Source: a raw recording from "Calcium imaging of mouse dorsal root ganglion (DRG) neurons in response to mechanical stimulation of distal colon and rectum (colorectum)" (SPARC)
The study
The authors image dorsal root ganglia (DRGs) ex vivo, still connected to the mouse colorectum, to characterise how colorectal sensory neurons respond to mechanical and chemical stimuli and where in the ganglia they lie.

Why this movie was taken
It is one of many recordings, made from several ganglia and mice to survey responses to distension, mucosal shear and chemicals. This is the L6 DRG of a male mouse, 18 weeks, zymosan group (not explained in the record). VGLUT2 sensory neurons express GCaMP6f (brighter when calcium rises); only a small share of a ganglion's neurons serve the colon. The stimulus, read from the file name, is probably graded distension (15 to 60 mmHg); onset times are not recorded. Top: widefield fluorescence, reduced in size. Bottom: same field, aligned, each spot's rise over baseline relative to its surroundings (black none, white 6%), lightly smoothed. It hides whole-field changes; movement, focus shifts or debris can light it up, and rings or crescents when tissue shifts are probably dust. 175 frames, one in 12 kept, about 35 s (timing inferred from this mouse's other recordings); brief events may be missed. Scale unknown.

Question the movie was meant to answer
Do any neurons in this ganglion change calcium during the probable distension, and if so which, where and when?

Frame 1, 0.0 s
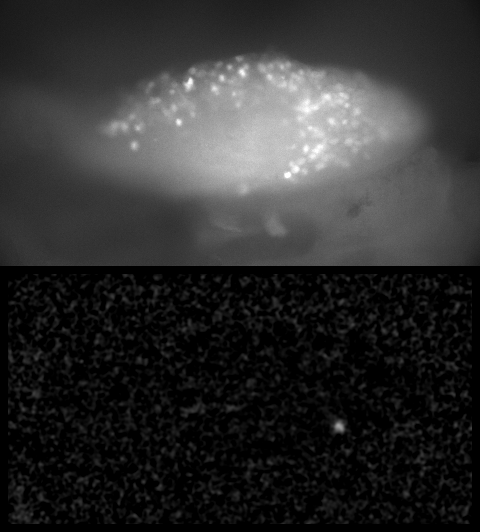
This L6 dorsal root ganglion holds the cell bodies of sensory neurons whose axons run to the colorectum in one direction and the spinal cord in the other. Many of its VGLUT2 neurons carry GCaMP6f and appear as round somata, one group along one margin and a dense group toward one end. The paler middle is probably largely axon bundles, with out-of-focus cells below. A soma's steady brightness mixes reporter expression, depth and resting calcium, so bright cells are not necessarily firing.

Normally, stretch of the gut wall opens mechanosensitive channels in the endings of colonic afferents. Spikes travel to the ganglion and invade the soma, where voltage-gated calcium channels open and GCaMP brightens; the signal outlasts the spikes. Probable graded distension should therefore pick out the few neurons supplying the colon, with low- and high-threshold afferents recruited at different pressures.

The ganglion is nearly quiet now, except that one soma-sized spot in the lower part of the dense group is already a few percent above baseline. It is probably one neuron with raised calcium. That could be spontaneous firing, perhaps sensitisation, or a stimulus already under way; a single frame cannot separate these, or exclude a local artefact.

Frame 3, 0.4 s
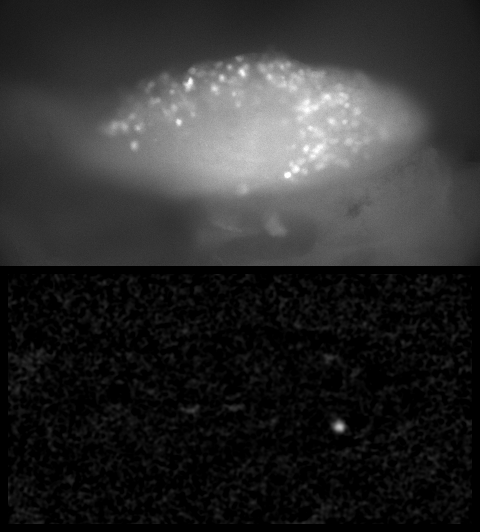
The same single neuron in the lower dense group is still holding its calcium up. Its spot stays soma-sized and in place at all three time points and ends level with or slightly brighter than at the start. That makes a one-frame noise fluctuation unlikely, although a stationary local artefact is still possible.

In other neurons, GCaMP6f after a single spike usually fades within several hundred milliseconds. A signal that does not fall over 0.4 s therefore fits continuing spikes, each letting in more calcium before pumps and mitochondria clear the last. Slow clearance after an earlier burst in a large soma could look much the same over so short a time.

No other neuron has clearly joined. A faint patch at the upper edge of the dense group is barely above the flicker, and the weak streaks over the pale middle do not look like somata. One active cell among silent neighbours does not suggest widespread recruitment by distension, and ongoing activity in that cell remains as plausible as a response.

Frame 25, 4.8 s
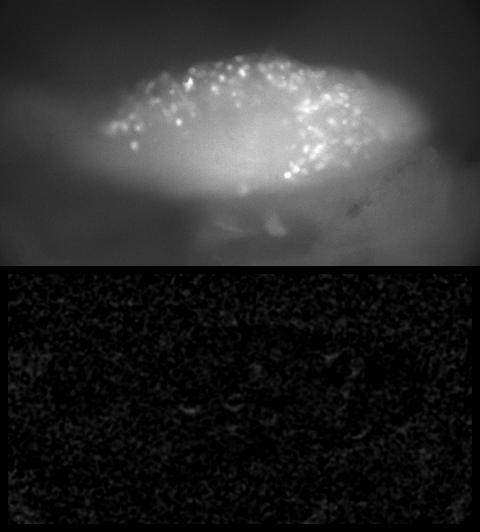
The active neuron in the lower dense group clears its calcium and returns close to baseline. Its signal is still strong at 1.2 s, falls to half by about 2.1 s, is barely above the flicker by 4.0 s and nearly gone at 4.8 s, staying in place throughout. This smooth decay makes a fixed local artefact unlikely and fits a real calcium transient.

The cell has probably stopped or greatly slowed its firing, so calcium entry no longer keeps up with removal by plasma membrane and ER pumps and mitochondria. The decline over seconds is slower than GCaMP6f's own off-rate, as expected of a large, well-buffered soma after a burst. Its earlier hold therefore need not have meant continuing spikes.

A second neuron, higher in the dense group, probably fires very briefly: a weak, compact spot appears at 1.2 s, peaks near 1.4 s and is gone by 2.0 s, fitting one or a few spikes. The faint arcs that persist are probably dust, since the ganglion holds still. Both events could be spontaneous, or the first could follow a stimulus begun before recording. Sustained distension-driven firing is not evident here.

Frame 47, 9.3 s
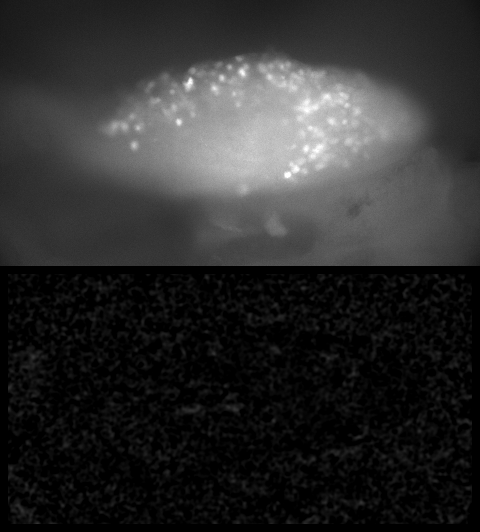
A third neuron, at the lower tip of the dense group beside its brightest soma, fires a brief calcium transient. It is at baseline at 5.2 s, clearly raised by 5.6 s, slightly weaker at 6.2 s, faint at 7.0 s and nearly back to baseline by 7.8 s. It stays in place with a fast rise and slower fall, which fits a short spike burst opening voltage-gated calcium channels, followed by clearance.

This is not the neuron active at the start, which lies several soma widths away, farther into the dense group, and has stayed quiet since its signal decayed. So three different cells have now been active one after another, each alone or nearly so and each for a second or a few. That pattern fits scattered spontaneous bursting, perhaps reflecting altered excitability, although small gut-wall movements reaching different endings could also produce it. The fall here is quicker than the first cell's, so the burst was probably shorter or the calcium load smaller.

The ganglion itself holds still, the bright neighbouring soma does not rise, and no other soma clearly joins through 9.3 s, so there is no graded recruitment yet.

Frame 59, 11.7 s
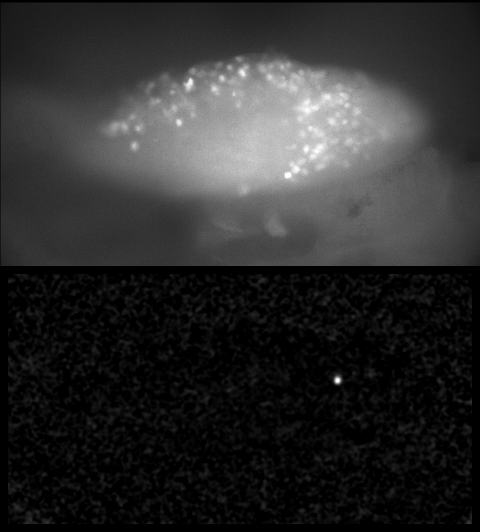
The neuron higher in the dense group that flickered weakly near 1.4 s now fires hard, just as the whole ganglion is displaced. The ganglion, still until now, starts to shift at 11.1 s and settles by 11.7 s a fraction of a soma's width away. The neuron's spot leaves baseline by about 11.3 s, is clear at 11.5 s and near the 6% ceiling by 11.7 s. A jump this fast fits a spike volley invading the soma and opening voltage-gated calcium channels; slow calcium leak or store release would usually climb more gradually.

The shift could be the colorectum filling and pulling on the attached nerve, which would make it a marker of a distension step. In a related preparation, pressure was given as 5 s steps of 15, 30, 45 and 60 mmHg (PMC6513768). If so, this is a colonic afferent recruited within a few tenths of a second of a step.

Movement can also light up a soma falsely, but one compact spot rising far above silent, equally bright neighbours is a poor fit to that. A coincident spontaneous burst is not excluded. The lower-tip neuron stays silent and no other soma clearly rises.

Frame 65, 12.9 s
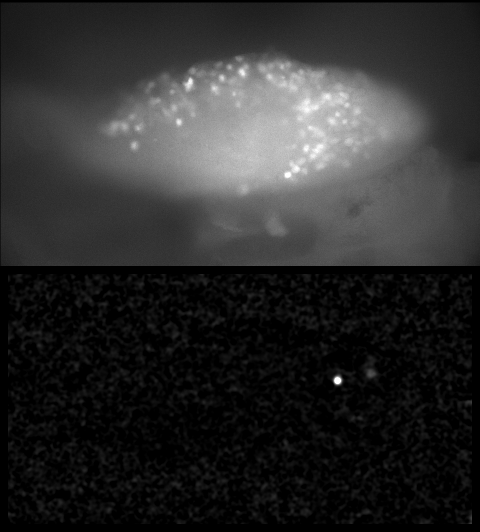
The strong neuron keeps its calcium high for as long as the ganglion stays displaced. It stays in place at the display ceiling from about 11.9 to 12.9 s, and its saturated core widens slightly. This rules out a passing particle or camera event and fits continued spiking that adds calcium as fast as it is cleared. The unsmoothed fluorescence rises about 15% over its surroundings and levels off, so firing has probably reached a steady rate rather than still accelerating.

A held response alongside a held displacement fits an afferent driven by maintained gut-wall stretch, if the shift does mark a distension step.

No neighbour convincingly joins. A dim, blurred patch toward the outer end of the dense group builds from about 11.7 s, just after the ganglion moves, and then stays flat. It could be a deeper, out-of-focus neuron, but timing tied to the shift fits refocusing of blurred tissue at least as well. The lower-tip neuron and the cell active at the start stay silent, so this is one clear responder, not yet recruitment of a group.

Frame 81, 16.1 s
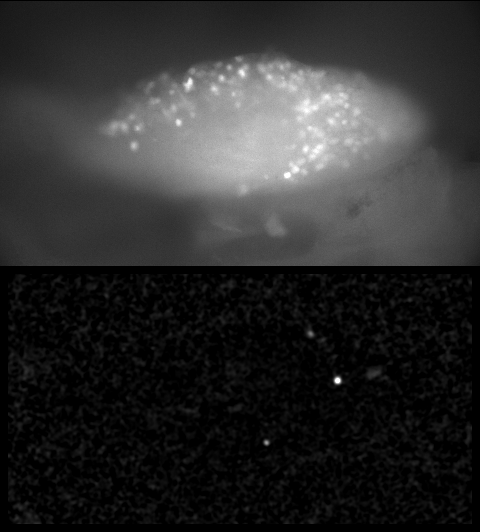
More neurons become active while the ganglion stays displaced, each with its own delay, which fits afferents of different sensitivity under one maintained stretch. The strong neuron holds its calcium at or near the ceiling through 16.1 s, over 4 s. Its unsmoothed signal stays almost flat before sagging slightly, fitting sustained firing rather than slow clearance from a high peak. A blurred cell nearer the outer end rises from about 13.3 s, peaks near 14.5 s and is almost gone by 15.5 s, probably a deeper neuron firing briefly. An upper-side neuron emerges from about 13.3 s and is brightest at 16.1 s.

The lower-tip neuron fires again, faint at 15.1 s, strong at 15.5 s and fading by 16.1 s. It also fired alone while the ganglion was still, so it may be bursting independently.

At 16.1 s the ganglion moves most of the way back, about 5 s after it first moved. That matches the length of one pressure step in a related protocol (PMC6513768), so this was probably the first distension step. The dim outer patch remains unproven. Separate locations and mismatched time courses make satellite-glia coupling or a focus shift poor explanations for the others, but without a pressure trace coincidence is not excluded.

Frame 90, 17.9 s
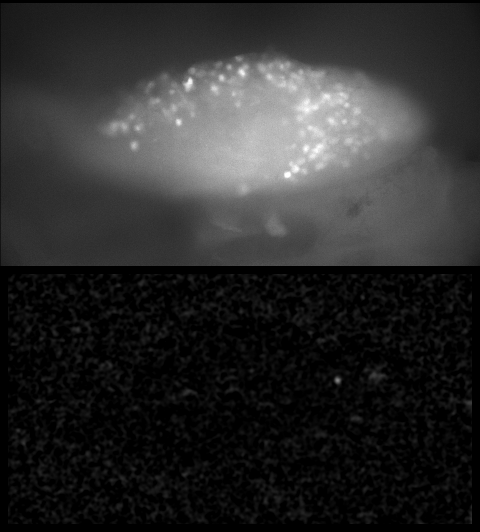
The active neurons quieten as soon as the ganglion has moved back, and the strong neuron starts again when it is displaced once more. The strong neuron leaves the ceiling from 16.3 s and falls to about a fifth by 17.5 s, then brightens in place from 17.7 s. The ganglion moves again at 17.5 to 17.9 s, roughly 1.5 s after its return. A fall this quick also makes slow clearance a poor explanation for the earlier plateau, so sustained firing fits better.

The upper-side neuron is almost back to baseline by 16.9 s, and the lower-tip neuron fades smoothly to near nothing by 17.9 s. The upper-side and strong neurons thus both fall from the moment the shift reverses, which fits release of gut-wall tension better than adaptation. The lower-tip cell was already clearing its burst before that.

The strong neuron's return with the second displacement strengthens the reading that a new pressure step has begun. The blurred outer patch, and a faint new patch below it, dim and strengthen with the movement itself, so they are probably refocused tissue or dust rather than recruited cells.

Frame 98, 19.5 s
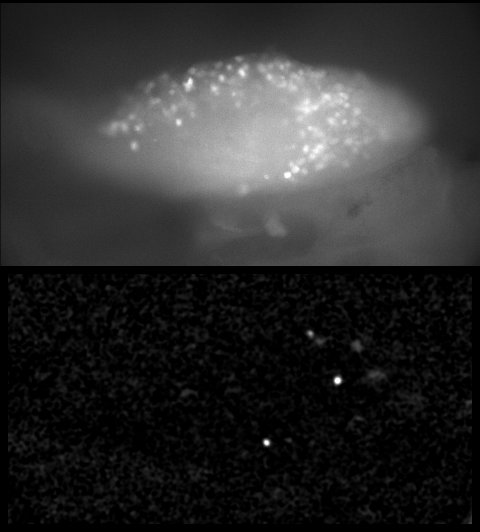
Much of the same small set of neurons is recruited again while the ganglion is displaced, which strengthens the case for a second distension step. The strong neuron climbs back near the ceiling by about 18.7 s and stays there, confirming renewed firing rather than refocusing. Its unsmoothed rise is about 11%, less than the roughly 15% of the first period, so it probably fires less or has adapted. The compact upper-side neuron rises gradually from 18.1 s, fitting spikes that add calcium slightly faster than it is cleared. A dimmer spot beside it follows the ganglion's shift closely and is less certain. The blurred cell nearer the outer end shows two small rises, near 18.4 and 19.5 s, fitting a few spikes each.

The lower-tip neuron joins abruptly, silent at 18.9 s and near the ceiling by 19.5 s, probably from a dense spike burst. It is now distinct in the raw fluorescence, where it was hardly visible, and its own fractional rise is probably larger than measured, because background light dilutes it. It fires about 1.5 s after the displacement began, against 4 s in the first period and with no displacement at all near 5.6 s, so a fixed pressure threshold fits poorly and independent bursting fits better.

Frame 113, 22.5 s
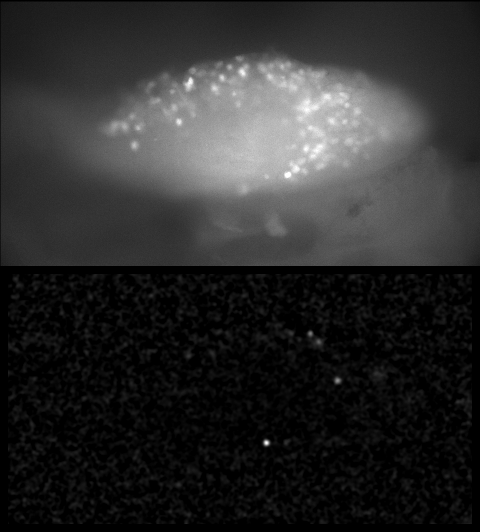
The strong neuron adapts while the ganglion is still held displaced, so its firing falls without an obvious easing of the stretch. It stays near the ceiling until about 20.3 s, then declines, with one short halt near 21.4 s, to a dim spot by 22.1 s. The ganglion begins to move back only at 22.5 s, again about 5 s after it was displaced. In the first period the same cell barely sagged, so its second response is both smaller and less sustained.

The lower-tip neuron fades until 21.1 s, then jumps back near the ceiling by 21.7 s and remains bright at 22.5 s. It fires a new burst while the strong cell is falling and nothing about the ganglion's position changes much, so intermittent bursting fits better than a shared pressure drive. Its visible bursts have come closer together, perhaps through rising excitability, but they are few.

The upper-side neuron stays moderately active with a dip near 21.2 s. The blurred cell nearer the outer end falls after 19.5 s, rises again at 20.9 s and falls once more. The ganglion is still at the time of that rise, so a few spikes are more likely than refocusing.

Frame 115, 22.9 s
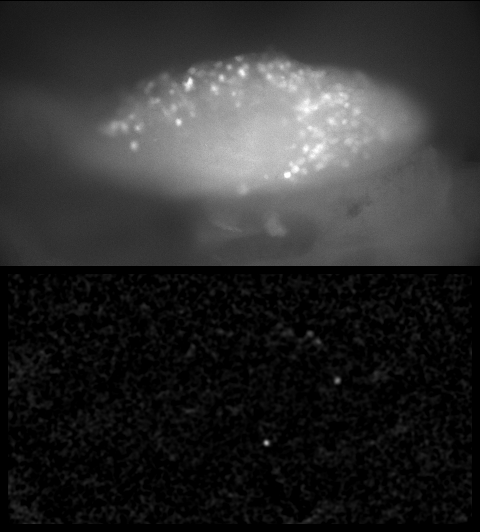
The ganglion moves back toward its starting position, completing the move at 22.7 s, and no new soma joins as it does. This looks like the end of the second distension step. The lower-tip neuron dims smoothly in place over 0.4 s but is still the brightest cell. This fits the end or slowing of its latest burst, with clearance now ahead of calcium entry.

The strong neuron does not keep falling straight away. It stays at a moderate level, even rising slightly to 22.7 s before dipping at 22.9 s. It had therefore probably not gone silent at 22.1 s, but kept firing slowly, roughly balancing clearance. Low-rate firing late in a held stretch would fit an afferent that adapts partially.

The upper-side neuron weakens slightly. The ganglion's movement could contribute to that small dimming, and to faint haze at the field's edges away from the active somata, but release of gut-wall tension would lower its firing at this moment too. The next second or so should separate these: a true release should be followed by continued decline.

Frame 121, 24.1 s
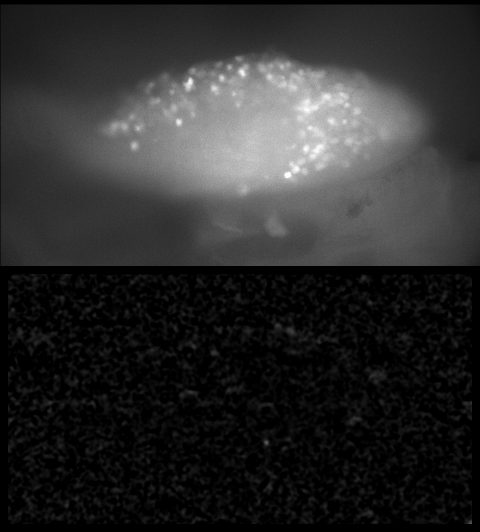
Nearly all the active neurons fall quiet together within about a second of the ganglion's return, which fits release of gut-wall tension. The strong neuron drops from a moderate level at 22.9 s to faint by 23.3 s and is lost in the flicker by 23.5 s. A small calcium load clears quickly once spikes stop, which would explain why this fall is faster than the one after its first long plateau.

The upper-side neuron fades over the same time and is near baseline by 23.5 s. The lower-tip neuron declines smoothly to a faint spot by 24.1 s, fitting clearance without a new burst. The first displaced period ended in the same way, with the strong and upper-side neurons falling at once, so independent bursts stopping by chance is becoming a weaker explanation.

The outer patch also weakens, then recovers as the ganglion is displaced again at 24.1 s, about 1.4 s after its return. The faint patches that appear then follow the movement and are not convincing recruitment, but the quieting is complete before it. The new displacement probably marks the start of a third step.

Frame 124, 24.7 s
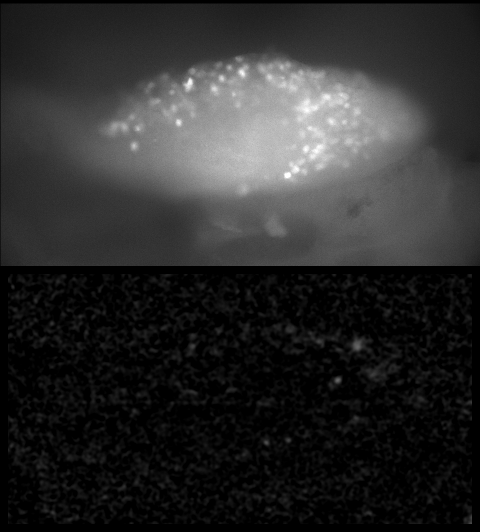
Two neurons in the dense group start firing again right after the ganglion is displaced for a third time, ending the near-silence after about half a second. The strong neuron, at exactly its earlier place, emerges from the flicker at 24.3 s and climbs through 24.7 s. The blurred cell nearer the outer end follows at 24.5 s and brightens too. Both are still well below the ceiling, so calcium entry has only begun to outpace clearance.

The strong neuron has now risen within about half a second of each of three displacements and fallen after both returns. A shared drive, most likely a new rise in gut-wall tension, explains this better than chance. The movement could help light up the blurred cell, but the stepwise rise of the compact soma fits a calcium transient better.

The lower-tip neuron remains faint, without a clear new burst, and the upper-side neuron does not recover much. The brightest soma beside the lower tip shows a weak spot, but its signal steps up and down with the ganglion's movements, so it is probably an artefact. At 24.7 s a faint rise just begins in the lower dense group.

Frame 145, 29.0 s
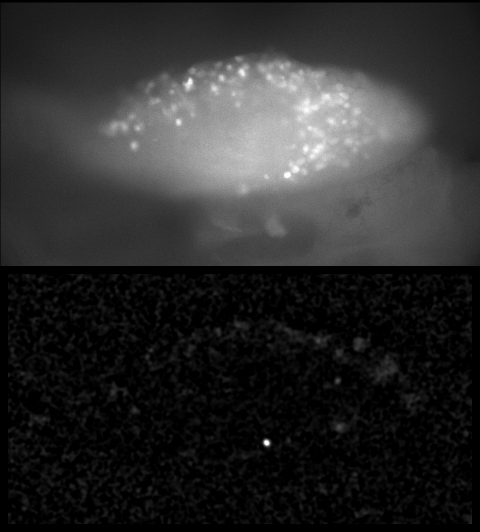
A lower dense-group neuron is recruited during this third displacement, the first time it has fired since the recording began. It is slightly blurred and sits exactly where the cell active at 0 s lay, so it is almost certainly the same neuron. It rises from 24.9 s, peaks near 25.8 s, dips at 27.0 s, peaks again near 27.8 s and is fading at 29.0 s, fitting two bursts. It was silent in the first two periods, so if the steps increase in pressure it behaves like a higher-threshold afferent, although its early activity shows it can also fire without a displacement.

The strong neuron fires only weakly, peaking near 26.1 s and fluctuating at a modest level until 29.0 s. Its response has shrunk with each period, which fits adaptation rather than encoding of rising pressure. The upper-side neuron manages only small, brief rises, while the blurred cell nearer the outer end gives several small ones.

The lower-tip neuron fires another dense burst after a quiet stretch: residual calcium fades by 27.6 s, and the cell jumps from 28.4 s to the ceiling by 28.8 s. About 7 s separate this burst's start from the last, so the closer spacing has not continued and independent bursting still fits best. Haze along the ganglion's upper edge strengthens, so drift or refocusing probably explains the broad outer patch.

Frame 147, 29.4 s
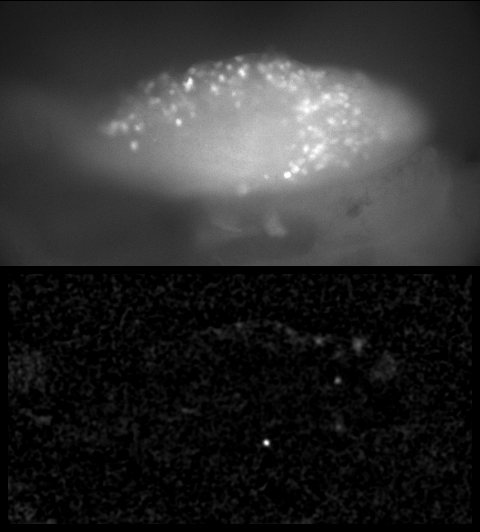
The ganglion moves back at 29.2 s, about 5 s after its third displacement, and most active neurons are level or falling. The lower-tip neuron has passed the peak of its burst, reached near 28.8 s, and has begun to clear calcium. It still sits near the display ceiling, but its saturated core shrinks. Spikes have therefore probably slowed or stopped, and pumps and mitochondria now remove calcium faster than it enters. Its burst began well into the displaced period, so its fall here need not be caused by the release.

The lower dense-group neuron continues to fade, as expected if its late burst is over or tension is easing. The strong neuron brightens modestly in place at 29.2 s and has stopped rising by 29.4 s, fitting a last few spikes, although the movement may contribute. After both earlier returns this cell fell within about a second, so the next second will test whether the same release has happened.

The blurred cell nearer the outer end also brightens. Its recruitment at this moment is unproven, because the haze along the ganglion's upper edge sharpens too as the ganglion moves.

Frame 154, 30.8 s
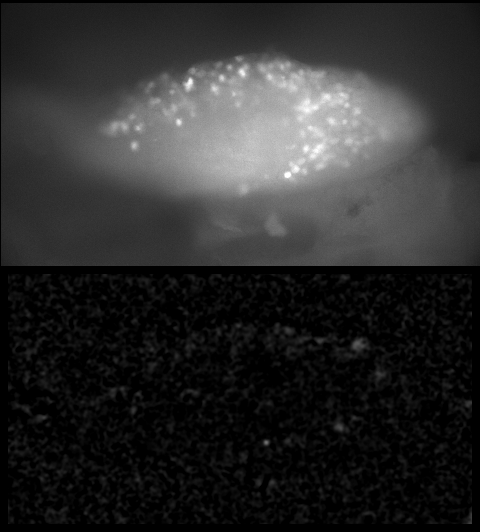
The strong neuron falls silent after the ganglion's third return, as it did after the first two. It fades from 29.4 s and is lost in the flicker by 30.0 s, so the small rise near 29.2 s was probably only a few last spikes. Repeated silence after each return is what an afferent driven by gut-wall tension should show, and is hard to get from independent bursting.

The lower-tip neuron clears its calcium without firing a visible new burst, dimming steadily in place from near the ceiling to a weak spot by 30.8 s. Pumps and mitochondria remove the load over a second or two, much as after its earlier bursts. The lower dense-group neuron sinks to a weak signal by 30.2 s, then brightens at 30.8 s.

That last change comes as the ganglion is displaced for a fourth time, at 30.6 to 30.8 s, so it needs to persist to count as firing. The outer patch largely fades along with the haze beyond the far end, so movement or refocusing explains it better than deeper neurons. The blurred cell nearer the outer end rises and falls once, peaking near 30.2 s while the ganglion is at rest, so it is not strictly tied to the displacement.

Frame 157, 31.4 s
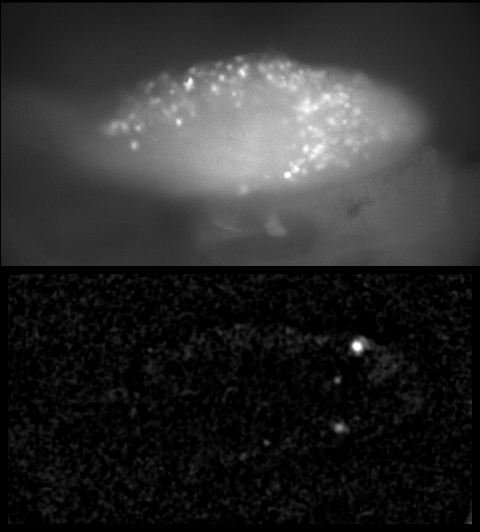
Three neurons of the dense group raise their calcium within about half a second of the ganglion's fourth displacement, while the lower-tip neuron keeps clearing its last burst. The cell nearer the outer end changes most: a compact, soma-sized core emerges within its blurred spot and climbs steadily to the display ceiling by 31.4 s. Movement should not raise one small core this far while the haze around it stays faint, so this is clear recruitment. A climb over several time points fits a spike train adding calcium faster than it is removed. Its rises in the earlier displaced periods were much smaller, so a fourth, stronger step could now be driving it harder.

The strong neuron emerges modestly from 31.0 s, suggesting a few spikes, far weaker than its first response. The lower dense-group neuron strengthens by 31.2 s and roughly holds, so it responds to the fourth displacement as it did to the third.

These near-coincident onsets favour a shared rise in gut-wall tension. The lower-tip neuron does not join, again behaving independently, and the upper-side neuron stays quiet. The broad, faint outer patch follows the movement and remains doubtful.

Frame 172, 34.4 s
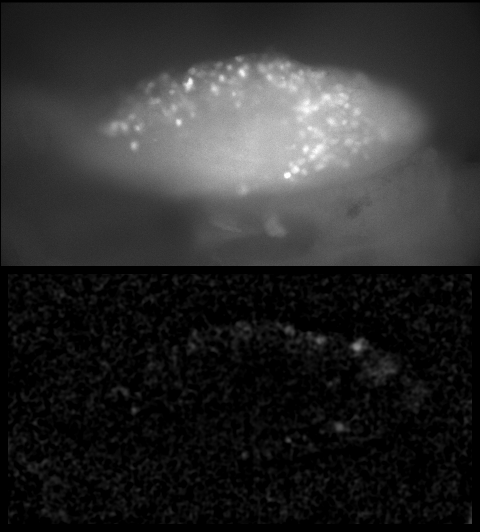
Three neurons each fire and then quieten on their own schedule while the ganglion stays displaced, which fits adaptation at different rates under a maintained stretch. The cell nearer the outer end stays at or near the ceiling through about 33.0 s, then dims in place to a modest spot by 34.4 s. Its spike train slows after about two seconds, leaving pumps and mitochondria to clear the calcium. The strong neuron, weak until 31.8 s, rises from 32.0 s, is bright from about 32.4 to 33.0 s and is lost in the flicker by 34.0 s, a short, late burst. The lower dense-group neuron dips, brightens again at 33.0 s, then fades, probably firing a few more spikes.

The lower-tip neuron finishes clearing and stays silent. Small patches along the upper edge strengthen slowly together, so drift explains them better than recruitment.

The displacement is held throughout, so this quieting is not a response to release. The set of responders has changed over the recording: the strong neuron dominated the first two periods, the lower dense-group and outer-end neurons the last two. Rising pressure with mixed thresholds would do this, as would fatigue of one cell and sensitisation of others.

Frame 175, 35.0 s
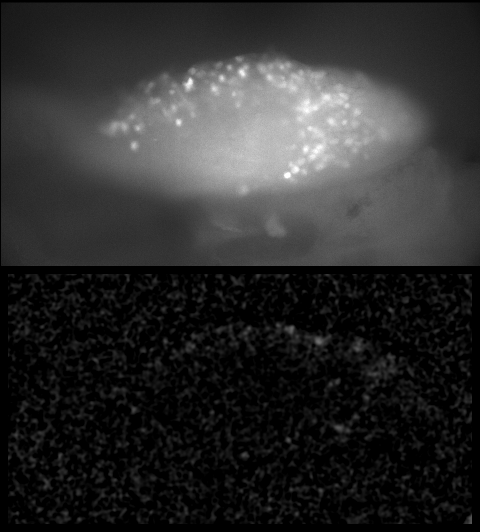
The recording ends with the ganglion still displaced and most active neurons nearly quiet, so they have probably adapted, not been released. The cell nearer the outer end holds a modest signal through 34.8 s and is faint by 35.0 s. The lower dense-group neuron also weakens, fitting little new spiking while pumps and mitochondria remove calcium. Flicker rises across the whole field at 35.0 s, so the size of that last drop is uncertain.

The strong neuron probably fires a few last spikes: a small spot emerges at its site at 34.6 s, persists at 34.8 s and weakens by 35.0 s. It looks slightly elongated, so a close neighbour may add to it. The lower-tip neuron starts no new burst, and the patches along the upper edge still look like drift.

Overall, a handful of neurons, nearly all in the dense group, change calcium repeatedly. The strong neuron follows four displacements of the ganglion and falls silent after each of the three returns seen; these displacements probably mark the distension steps. The lower-tip neuron bursts on its own schedule, so distension does not explain all the activity.

